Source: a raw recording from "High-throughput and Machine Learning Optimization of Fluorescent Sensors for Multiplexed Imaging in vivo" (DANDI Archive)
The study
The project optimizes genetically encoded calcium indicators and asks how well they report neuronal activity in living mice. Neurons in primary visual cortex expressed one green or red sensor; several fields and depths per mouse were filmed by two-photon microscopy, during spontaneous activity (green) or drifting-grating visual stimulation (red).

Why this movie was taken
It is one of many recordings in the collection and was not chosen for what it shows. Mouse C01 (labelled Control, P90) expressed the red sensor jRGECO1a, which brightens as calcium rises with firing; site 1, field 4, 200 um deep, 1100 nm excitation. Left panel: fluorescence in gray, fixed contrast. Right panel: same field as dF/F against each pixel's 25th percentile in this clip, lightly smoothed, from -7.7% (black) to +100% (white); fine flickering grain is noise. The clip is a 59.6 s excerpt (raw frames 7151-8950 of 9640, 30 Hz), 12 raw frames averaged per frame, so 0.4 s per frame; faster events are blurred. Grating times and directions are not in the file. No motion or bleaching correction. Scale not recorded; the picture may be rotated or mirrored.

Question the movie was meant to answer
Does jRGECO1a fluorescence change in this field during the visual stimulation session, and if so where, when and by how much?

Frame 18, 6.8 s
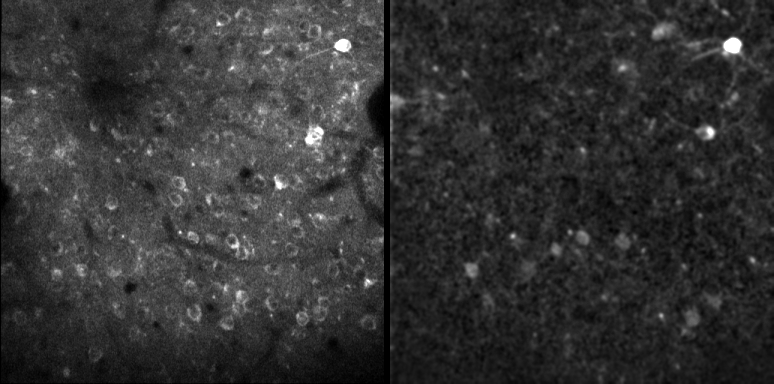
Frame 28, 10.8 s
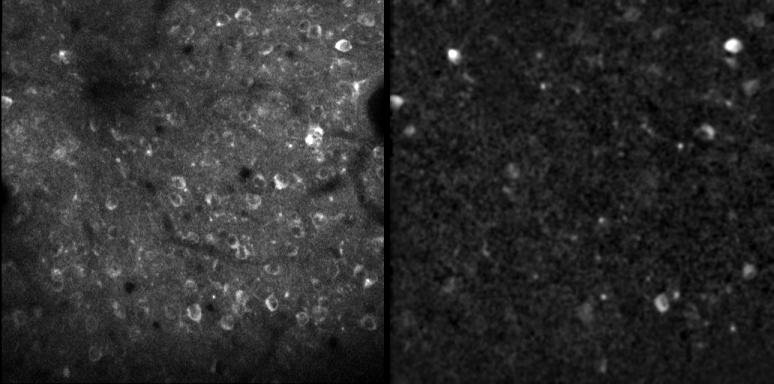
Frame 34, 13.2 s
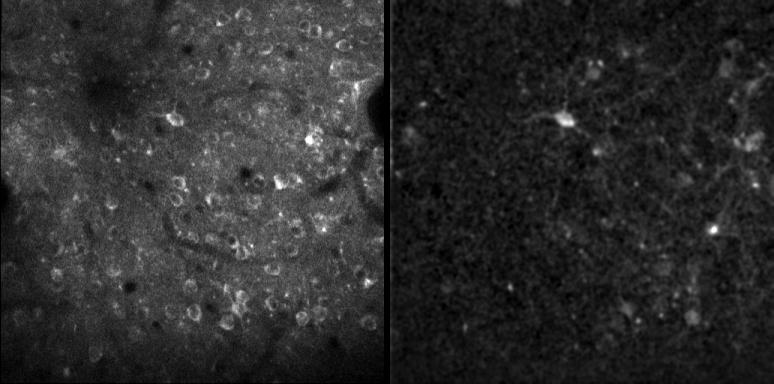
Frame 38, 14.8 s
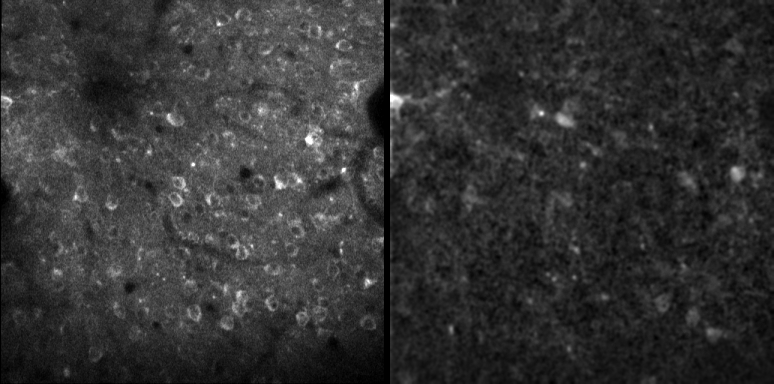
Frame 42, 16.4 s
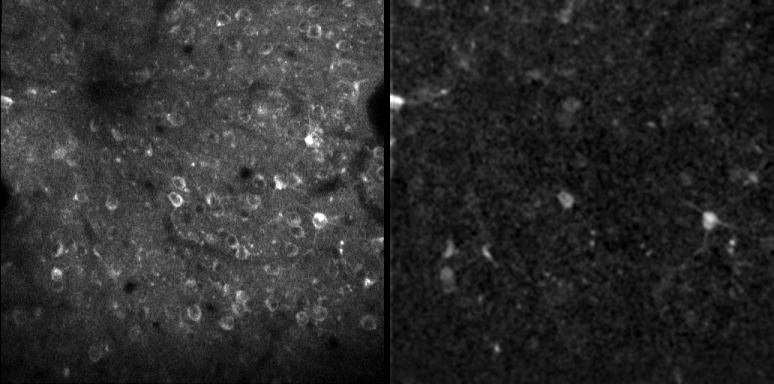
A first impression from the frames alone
Some of the same neurons return about four 8 s cycles (32 s) later. Matched by position, several events the notes treat separately come from the same cells. The corner neuron that is maximal at 6.8-10.8 s is raised again, more weakly, at 38.4-42.4 s. The cell touching the bright soma is active at 6.8-10.8 s and again from 38.8 s. A central soma is modestly raised at 14.8-16.8 s and again at 47.6-49.2 s. The neuron of 22.8-24.8 s sits where the late neighbour lights at 57.6 s. Inference: if gratings step through eight directions in order, four steps is the opposite direction, so orientation-tuned cells would answer twice, often unequally. Against it, some of these cells also fire in other cycles, and strong cells such as the edge neuron do not return after 32 s.

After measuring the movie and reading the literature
Some visual neurons answer again 32 seconds later
In mouse visual cortex under moving stripes, a minority of active cells (23 of 144 in this field) light up again 32 s, or four stimulus cycles, later, probably because stripes of the same orientation come back drifting the other way, although no stimulus log is available to prove it.

The deciding test cannot be run: the files hold no grating times or directions, and a one-minute clip cannot reach the 64 s repeat. What follows is what the pixels show, then what is inferred.

Several neurons that light at one moment do light again about 32 s later. The corner neuron starts at 6.4 and 38.4 s, the cell touching the bright soma at 6.4 and 38.8 s, and the central soma at 14.8 and 46.8 s. The fourth example, the neuron of 22.8 s, returns after 34 s and is active in several other cycles. Most cells do not behave this way: 23 of 144 cells with a strong early event respond again at 32 s, against 9 at 16 s and 18 at 24 s. The images are stable to about a hundredth of a pixel, noise does not repeat, and the raw panel shows the same events. Smoothing or averaging cannot make a 32 s lag.

Averaged over cells the pattern is clearer. Autocorrelation among multiples of 8 s is highest at 32 s and lowest at 16 s, and remains without the named cells. All five other movies, spanning a second mouse and sensor, have a population peak near 32 s. Shuffling block order seldom matches it after detrending, but earlier versions of that test were not significant. Single-cell counts repeat the effect in one sister field (36 of 152) and not in the other (26 of 133, no more than at 24 s); the remaining movies have too few events.

The first reader's explanation is the best available, at about 80%. The recording length of 321 s matches the protocol published for these sensors: 4 s gray, 4 s grating, eight directions 45 degrees apart, five repeats. If directions advance in order, stripes are orthogonal after 16 s and parallel but reversed after 32 s. Orientation-tuned cells should then be least alike at 16 s and most alike at 32 s. Counting trials from the first frame predicts the active phase in four of six movies, this one included, and fails in two. The order, and that the return is the opposite direction, are untested; a four-stimulus loop would look similar.

Biologically this is textbook. Orientation-tuned responses of jRGECO1a neurons to eight grating directions are published, and superficial neurons are known to respond substantially to the opposite direction. No source paper was found. Nothing new about the cortex is left.

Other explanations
1. A shorter set of stimuli that repeats identically every 32 s, not the opposite direction: about 10%. For: it would give the same peak, and 321 s is also ten 32 s loops. Against: published protocol has eight directions. Cells differ in which pass is stronger within a block pair (15 first, 5 second, 4 similar; then 8 and 8), which fits direction preference but also single-trial variability.
2. Random direction order with chance coincidences: about 5%. For: only two or three 32 s pairs per clip; earlier permutation tests were not significant. Against: same lag in six movies, pooled p about 3e-6 after detrending, and persistence without named cells.
3. Slow spontaneous or arousal rhythm near 0.03 Hz: about 4%. For: no unstimulated control; strong activity off the predicted phase in 587 and 593. Against: the peak stays after subtracting the population mean.
4. Instrument or processing artefact: about 1%. For: dark patches carry some correlation at other lags. Against: 0.013 px drift, no 32 s signal in those patches, no repeated noise, same events in the raw panel.

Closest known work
Nearest: PMC4846379 (Dana 2016, opened). Same sensors, V1, and a protocol of matching length (4 s + 4 s, eight directions, five trials, 320 s); the Figure 3b caption describes single-cell traces over eight directions, tuned to orientation. Different: trials aligned to known directions; the passages read do not give presentation order or describe a 32 s return. What is left as new: nothing biological.
PMC6181368 (opened): transgenic jRGECO1a, eight directions, tuned V1 responses; different expression method.
PMC7092962 (opened): superficial L2/3 responds more to the null direction than deeper layers, direction modulation 0.22 rising to 0.53 in L4 in the strongest responders; 16 directions. This property would produce such a return.
PMC3779894 (opened): defines the preferred-versus-opposite direction index; only that passage was read.

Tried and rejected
Everything that went against the reading:
- Block similarity without detrending: main p 0.13, 0.125; pooled 0.32. After linear detrending, peak-based ROIs and frame-matched similarity: main 0.022-0.044, pooled 3e-6, stable to 0-0.8 s shifts. This is a later analysis choice and the pooled p assumes independent movies although they come from two mice, so it is likely optimistic.
- In a check, 587 and 593 have a higher similarity at 47.6 and 46.8 s than at 32 s (few frame pairs there); 576 is nearly equal at 32 and 40 s (0.166, 0.164); 581 peaks at 33.6 s.
- In 581, 24 s rather than 16 s was the least similar multiple.
- Grid patches of the raw panel in 576 had the maximum at 8 s; patch means in all three jRCaMP1b movies are shallow.
- Single-cell counts: no 32 s excess in 593, 0 of 11 in 585 at any lag, so that strict test is insensitive there.
- Predicted grating phase fails in 587 and 593.
Display smoothing, 12-frame averaging and a 25th-percentile baseline act within about a second or on the whole clip and cannot create a 32 s lag; excerpting limits the clip to two or three 32 s pairs and can make a chance match look stronger.

